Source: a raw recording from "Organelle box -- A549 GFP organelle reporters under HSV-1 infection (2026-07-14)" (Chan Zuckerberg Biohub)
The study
Live human lung adenocarcinoma cells (A549), each well carrying one GFP-tagged organelle marker, are filmed uninfected or infected with mCherry-tagged herpes simplex virus 1 at MOI 3, on a spinning-disk confocal.

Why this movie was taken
It is one of 18 uninfected control fields for this marker (wells A2, B2), to compare with 32 infected fields (wells C2, D2); it was not chosen for what it shows. Four panels of one field: top left, GFP-tagged EDC4 (P-body marker); top right, label-free phase; bottom left, the virus's mCherry channel; bottom right, Hoechst (DNA). The marker name is doubtful: the pattern matches ATG101 (autophagosome formation sites) on other plates, so two lines may have been swapped. Seven frames, at 0, 3, 6, 9, 12, 15 and 18 h after virus was added to the infected wells (none here). 0.351 µm per pixel. GFP is a maximum projection that may not span the whole cell depth; the other panels are single planes. Fluorescence is shown at gamma 0.7, fixed contrast, and may saturate. Bleaching, drift and focus are uncorrected. Cells can move, divide or detach unseen between frames.

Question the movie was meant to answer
Without virus, how do the GFP pattern, cells and nuclei look over 18 h, and does anything change?

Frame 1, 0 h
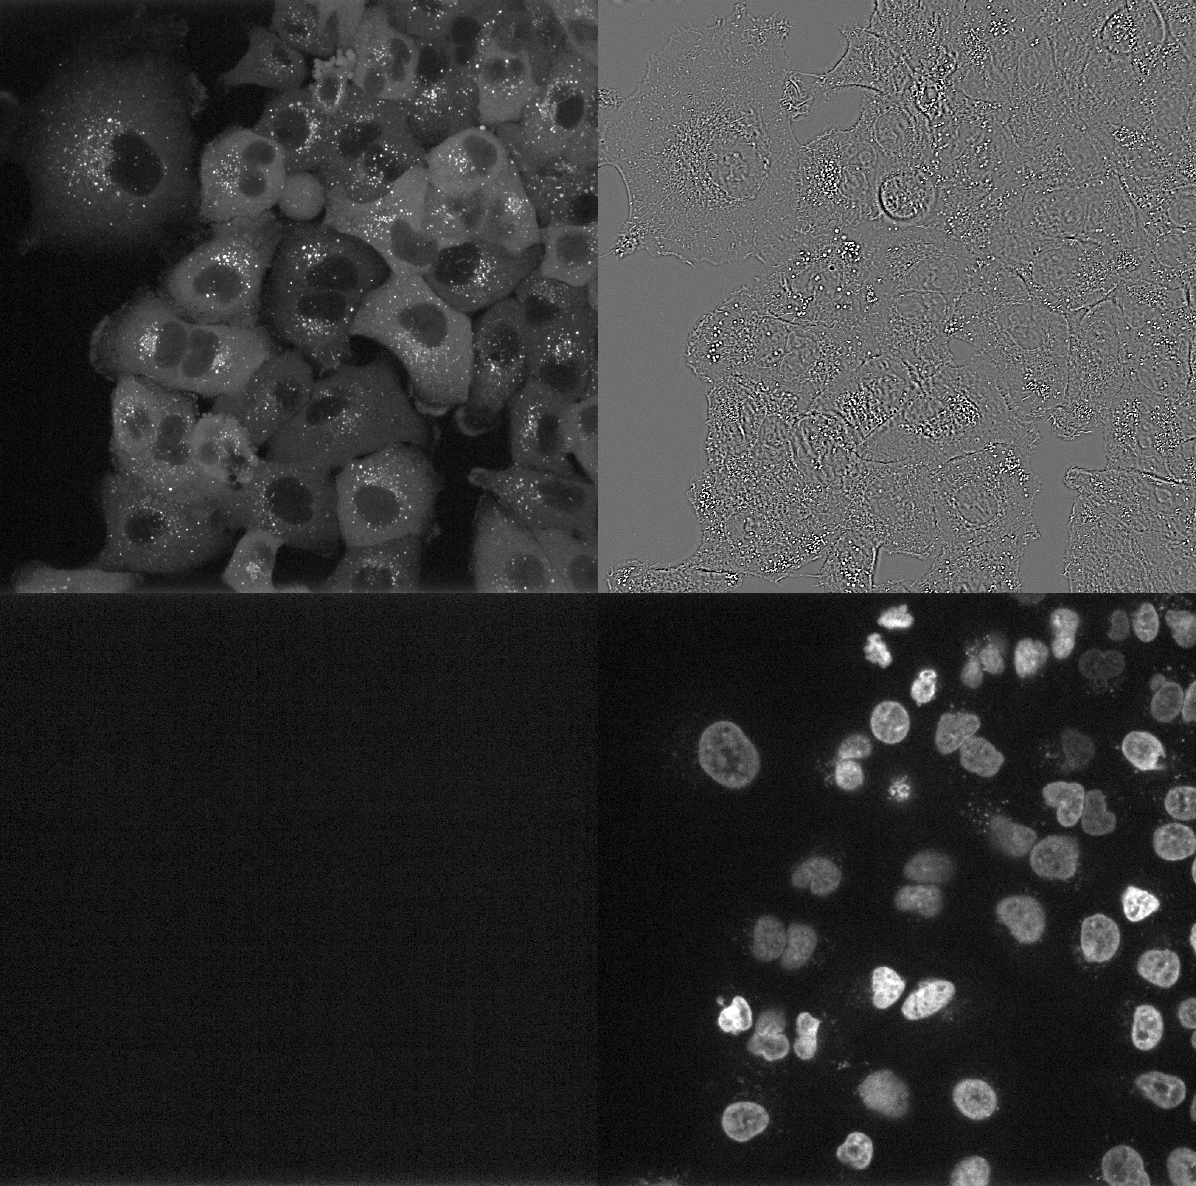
These are A549 lung adenocarcinoma cells, an epithelial line that grows in cohesive islands. EDC4, the named marker, scaffolds mRNA decapping in P-bodies, cytoplasmic condensates that store or degrade untranslated mRNA. ATG101, the possible alternative, belongs to the ULK1 complex, which gathers where autophagosomes form, especially during starvation. Either compartment could be altered by HSV-1, which reshapes mRNA turnover and counters autophagy, so this uninfected field sets the baseline for crowding, division, stress and 18 h of imaging.

At the start, most cells are spread and attached, forming an island with open space at its margin. The tagged protein is diffuse in the cytoplasm, largely excluded from nuclei, and concentrated in many puncta, often clustered beside the nucleus. That crowding fits a membrane-associated compartment at least as well as scattered P-bodies, but it cannot identify the protein. Expression varies between cells.

The population is heterogeneous: several cells look binucleate, and one very large cell, with a nucleus of about 420 µm² against a typical 150 µm², is probably polyploid. One rounded cell holds small, clumped DNA in nearly even GFP with very few puncta, probably a mitotic cell, though a dying one is possible. Near the island's upper edge, two ragged, condensed nuclei of similar size face each other across a cell border, probably sisters just out of mitosis, each with puncta nearby. A third compact nucleus sits in a blebbing cell, which may be stressed, dying or still spreading. Faint extranuclear Hoechst specks may be dye in lysosomes or mitochondrial DNA. The mCherry channel shows no viral signal, as expected.

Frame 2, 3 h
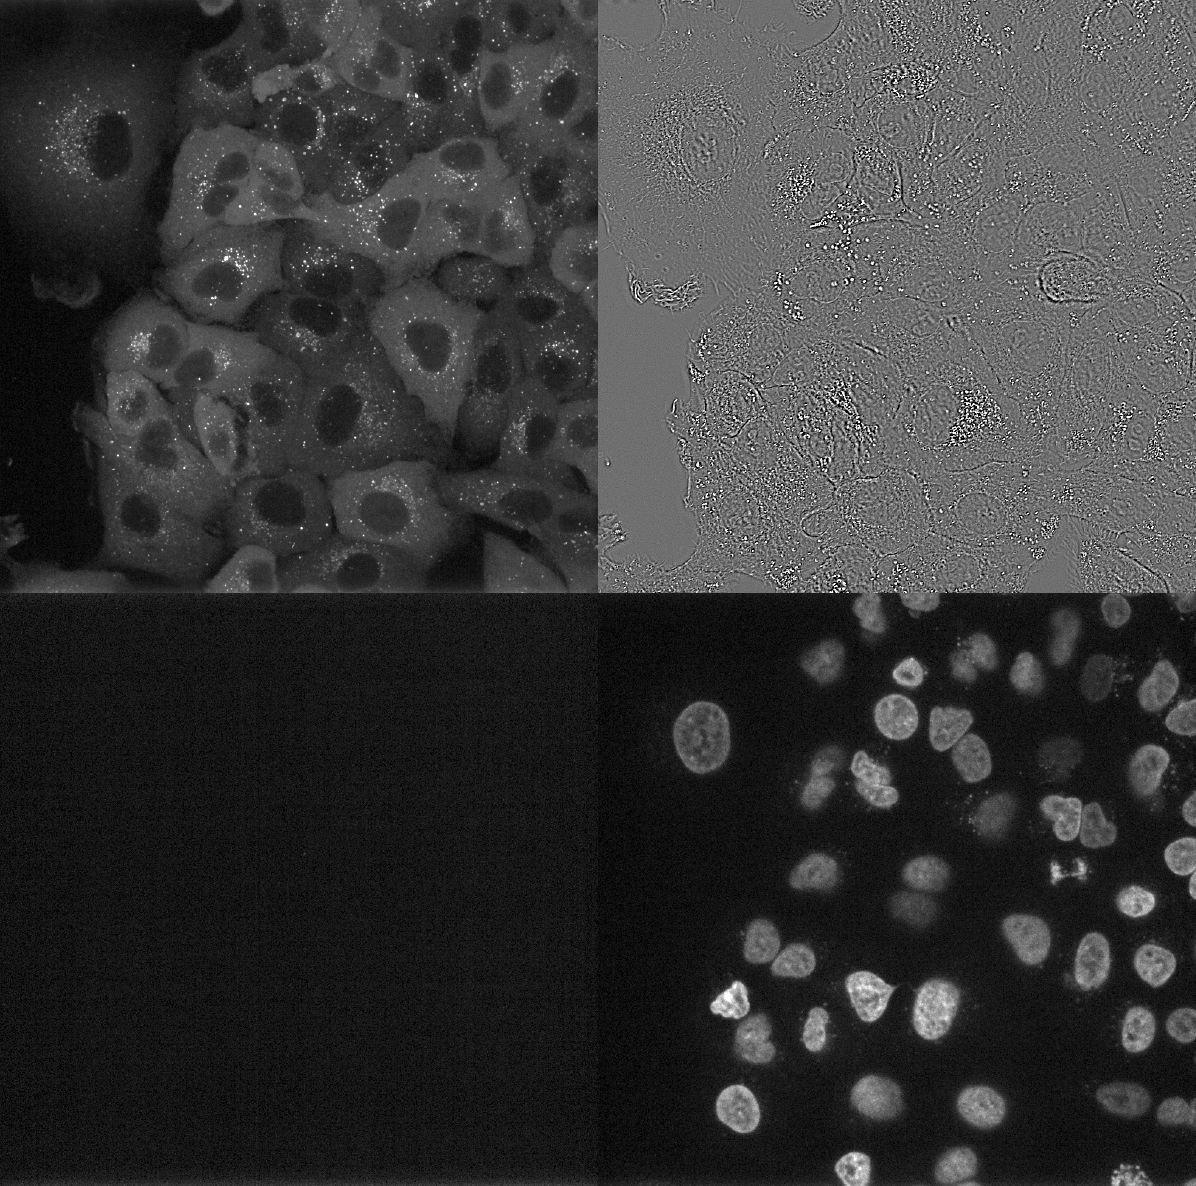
The uninfected population is cycling and spreading. One rounded cell toward the right of the island is in anaphase, its two chromosome sets already apart but still joined by a thin DNA strand. This is probably a chromatin bridge, a segregation error common in aneuploid cancer lines. The anaphase cell contains about as many tagged puncta as its interphase neighbours, so puncta are either not fully lost in mitosis or already back by anaphase. A cell cut by the lower border has clumped chromatin and few puncta, probably late prophase or prometaphase.

Two bright nuclei lower in the island have enlarged by more than half and dimmed. One tapers to a point, from which a faint DNA thread arches to the other. They are probably sister nuclei decondensing in early G1, still tethered by a second bridge.

The rounded cell from 0 h was probably mitotic, not dying: a flattening cell with closely apposed, lobed nuclei now lies beside its old position. The ragged upper pair has decondensed, as sisters leaving mitosis should, and the blebbing cell is still attached with an intact nucleus. The binucleate label also looks doubtful for at least one pair, which a cell border now seems to separate.

Cells have spread into much of the gap inside the island, as epithelial cells do when space is free. Interphase cells keep their perinuclear puncta, and no mCherry appears.

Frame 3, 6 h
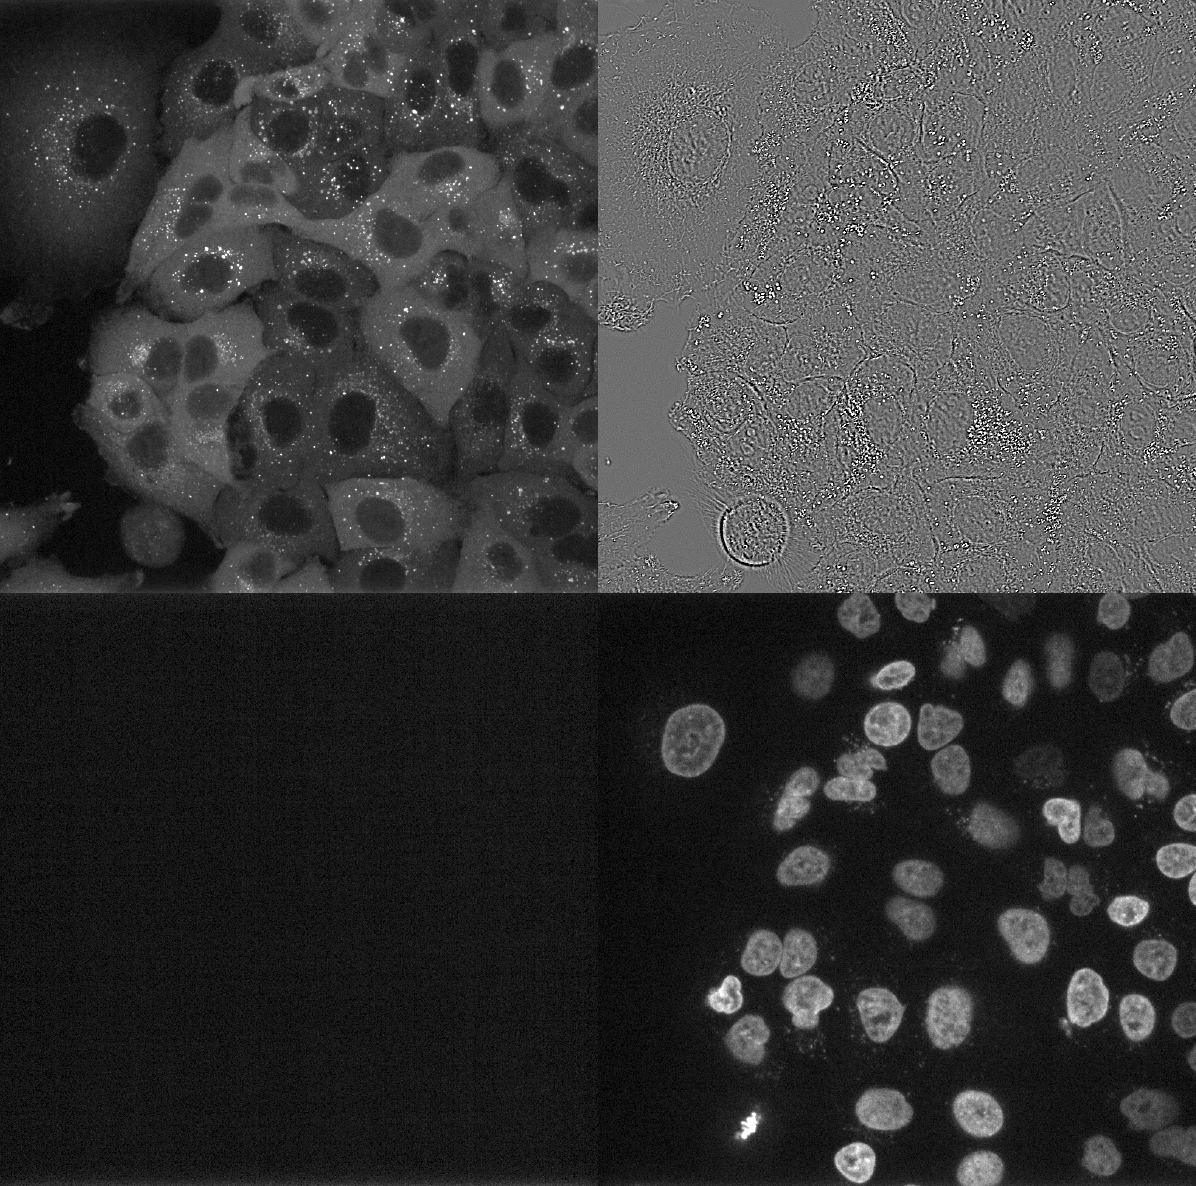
The uninfected cells keep dividing. The anaphase cell has finished separating its chromosomes: two dim, decondensed nuclei now lie in its place, with tagged puncta gathered near them. Both nuclei are lobed, which fits imperfect segregation after the suspected bridge, though early G1 nuclei can also look irregular.

At the island's lower free edge, a cell that had a normal interphase nucleus has rounded up and condensed its chromosomes into a compact, ragged plate, probably prometaphase or metaphase. Its GFP now fills the cell without a nuclear void, as expected once the envelope breaks down, and hardly any bright puncta remain. P-bodies are thought to dissolve in mitosis, and autophagosome formation is repressed at mitotic onset (PMC7138195), so this does not identify the marker; rounding may also lift puncta out of the projected depth.

The tapered nucleus keeps only a blunt point and its DNA thread is no longer seen, so that bridge has probably resolved, broken or left the focal plane. A compact, bright nucleus at the left margin persists yet still excludes GFP, arguing against open mitosis. Nearby, the small nucleus of a compact, vacuolated-looking cell has expanded and become lobed while its cell appears to have spread, which favours recovery over death. Beside it lies a large space lacking both GFP and DNA, perhaps a vacuole or a gap between cells. Edge cells have spread toward the giant cell, and no mCherry appears.

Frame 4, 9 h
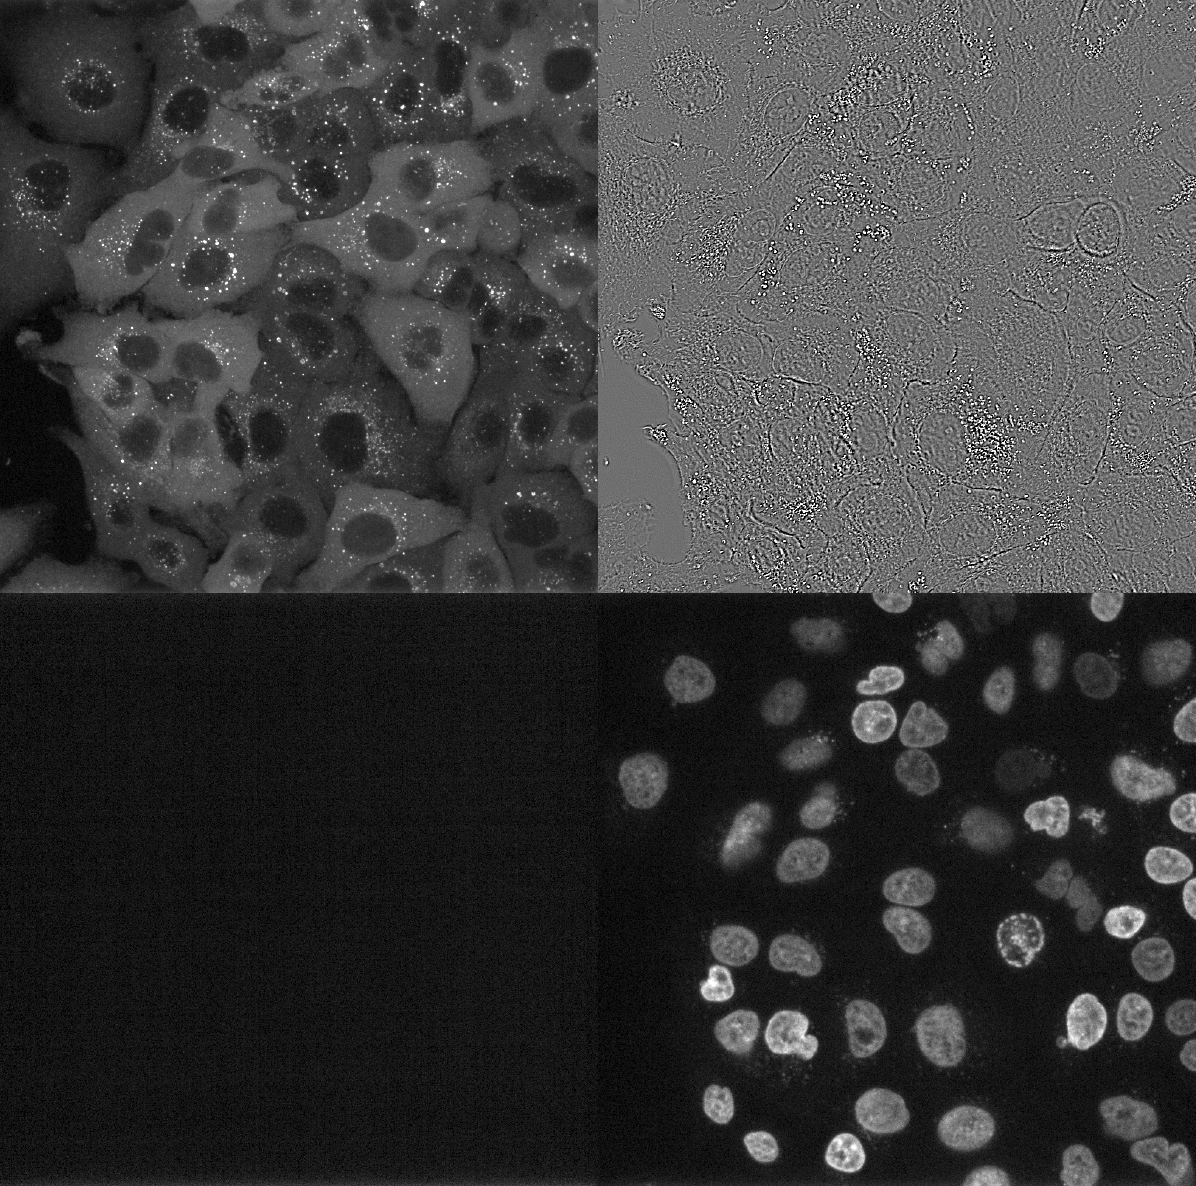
The uninfected cells divide briskly. The mitotic cell at the lower edge has completed division, leaving two small nuclei, each again excluding GFP and surrounded by tagged puncta, so the mitotic loss of puncta was reversible. The giant cell has probably divided too: two dim, spread cells now occupy its place. Their nuclei measure about 220 and 250 µm², roughly twice the 105–115 µm² of the new daughters at the lower edge, and together hold about as much Hoechst signal as the giant nucleus did at 6 h. That fits a polyploid parent dividing in two, although a single plane samples DNA only roughly and replacement by migrating cells cannot be excluded.

Two more cells are entering mitosis. One in the island's centre has condensed its chromatin into clumps lining the nuclear edge, typical of prophase, while puncta remain around its nucleus. Toward the right, a cell has rounded up with ragged chromatin and fairly even GFP, probably prometaphase. Together they suggest that puncta disperse after condensation begins, probably near envelope breakdown.

Spreading and migration have closed most of the gap beside the former giant cell. No mCherry appears.

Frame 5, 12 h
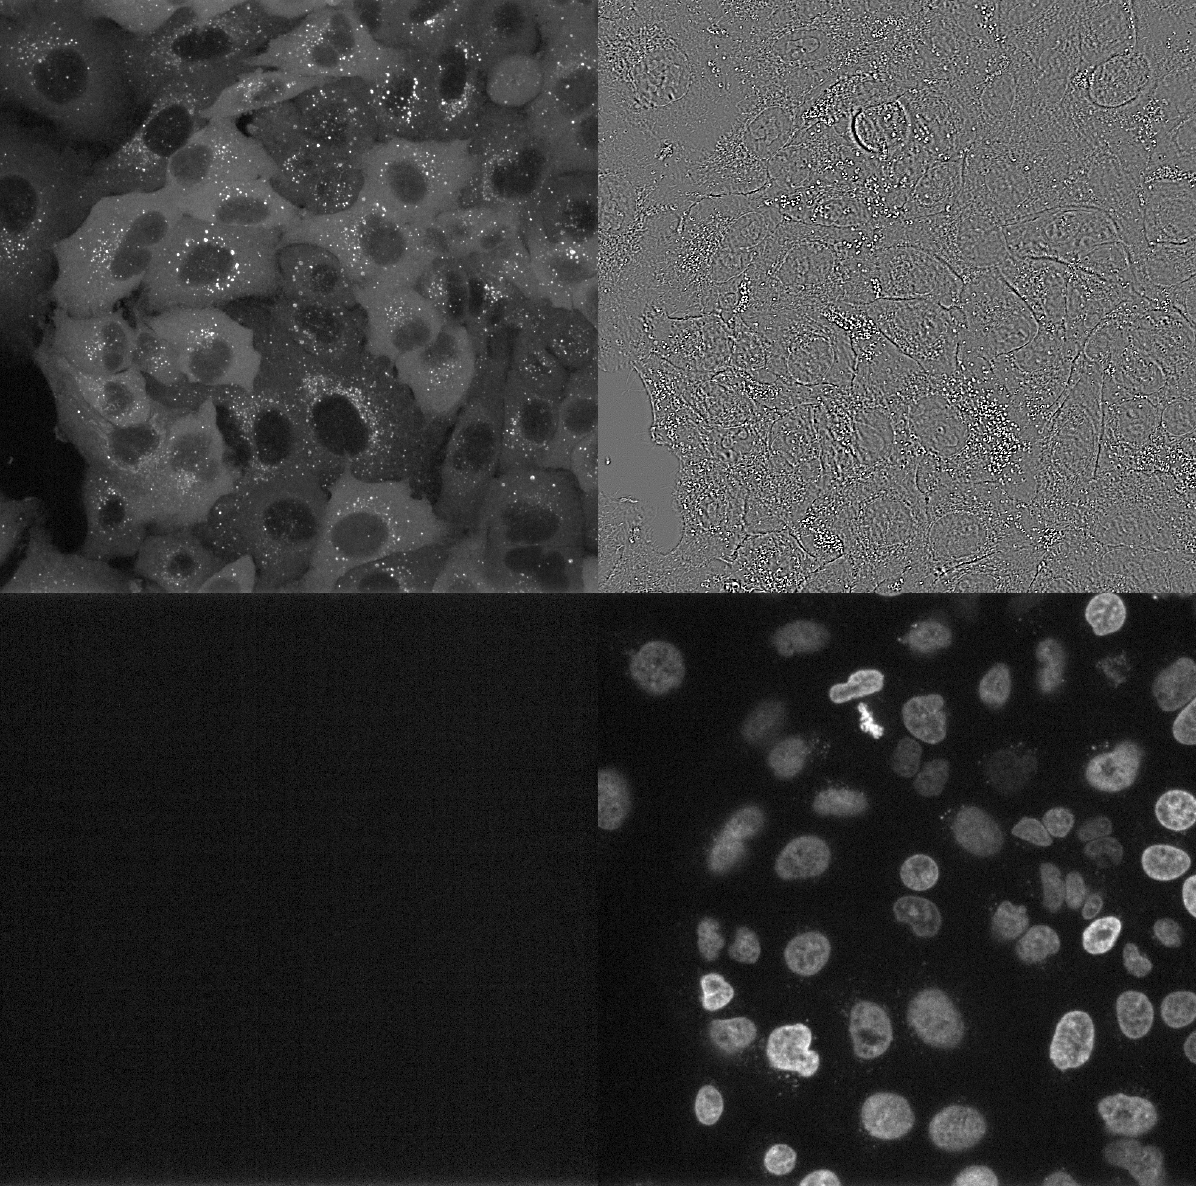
The uninfected cells are completing divisions and starting new ones. The central prophase cell has left two nuclei, each excluding GFP, with tagged puncta again nearby. Two pairs of small nuclei now lie where the prometaphase cell and its bright, lobed neighbour were; at least one pair is probably its daughters. Single nuclei elsewhere, including one at the left margin, have also probably given rise to pairs.

Two more cells have rounded up. One near the island's top has aligned its chromosomes into a ragged plate, probably late prometaphase or metaphase. It stands where a large, round, bright nucleus lay at 9 h, whereas the compact bright nucleus beside it persists: its once-blebbing cell has simply spread and the nucleus lengthened, which argues against a dying cell. Puncta still overlie the area around this plate, though neighbours may supply them. Another cell, toward the upper right, has ragged chromatin, and its GFP has gone from punctate around a clear nucleus to nearly even throughout, repeating the earlier mitotic pattern.

One daughter of the bridged anaphase, lobed since 6 h, now appears as a nucleus with a separate smaller DNA body, as mis-segregated chromosomes can produce. Other compact or notched bright nuclei persist without fragmenting, which argues against rapid apoptosis. Interphase puncta remain, and no mCherry appears.

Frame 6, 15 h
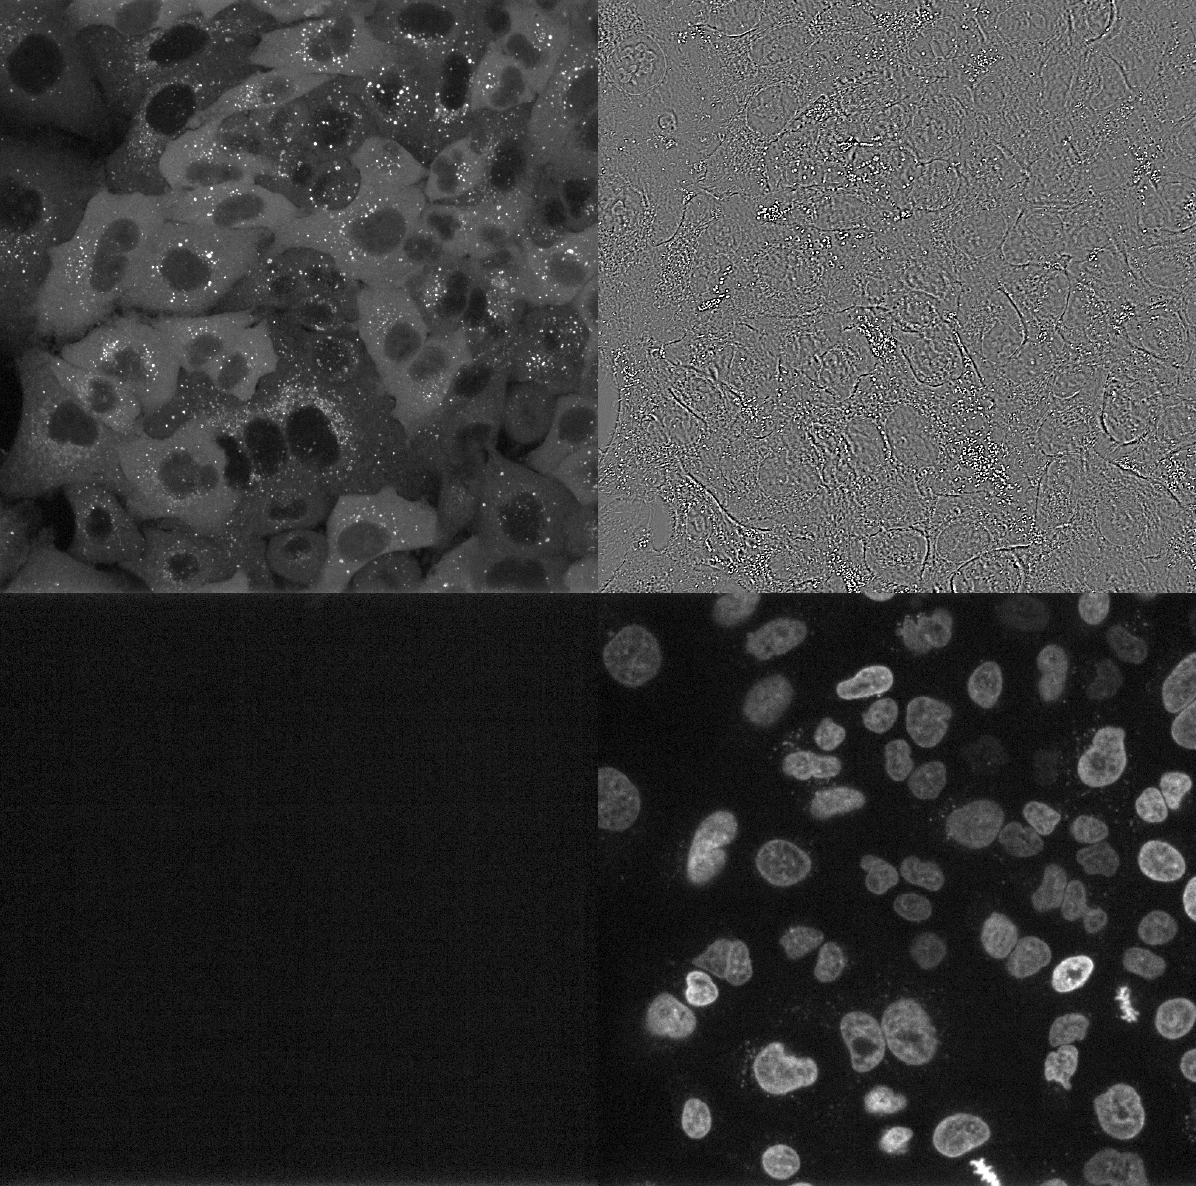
The uninfected cells are still proliferating quickly. The cell that was rounding up toward the upper right now appears as two dim nuclei that exclude GFP, with puncta nearby, so the even GFP of mitosis again proved temporary. The metaphase plate near the top has gone; smaller nuclei lie nearby, though neighbouring divisions make exact parentage uncertain. Single nuclei at the left-centre, right edge and lower part of the island have also been replaced by close pairs, probably divisions completed between frames. Two more cells now hold narrow metaphase plates, one at the lower right and one at the bottom; the lower-right cell is rounded with nearly even GFP.

The two lower nuclei that shared a DNA thread at 3 h have moved together and touch, with one band of puncta arching over both and no clear border left between them. They may now share one cytoplasm, as happens when a bridge delays the final cut and the daughters fuse back, but tightly overlapping cells could look the same. One nucleus in the former giant cell's territory has grown to about 330 µm², more than twice the typical size, as expected if the giant's daughters inherited extra genome copies.

Migrating edge cells have almost closed the gap at the left margin. Interphase cells that can be matched to 12 h gain or lose a few puncta with no common trend. No mCherry appears, and there is no clear cell death.

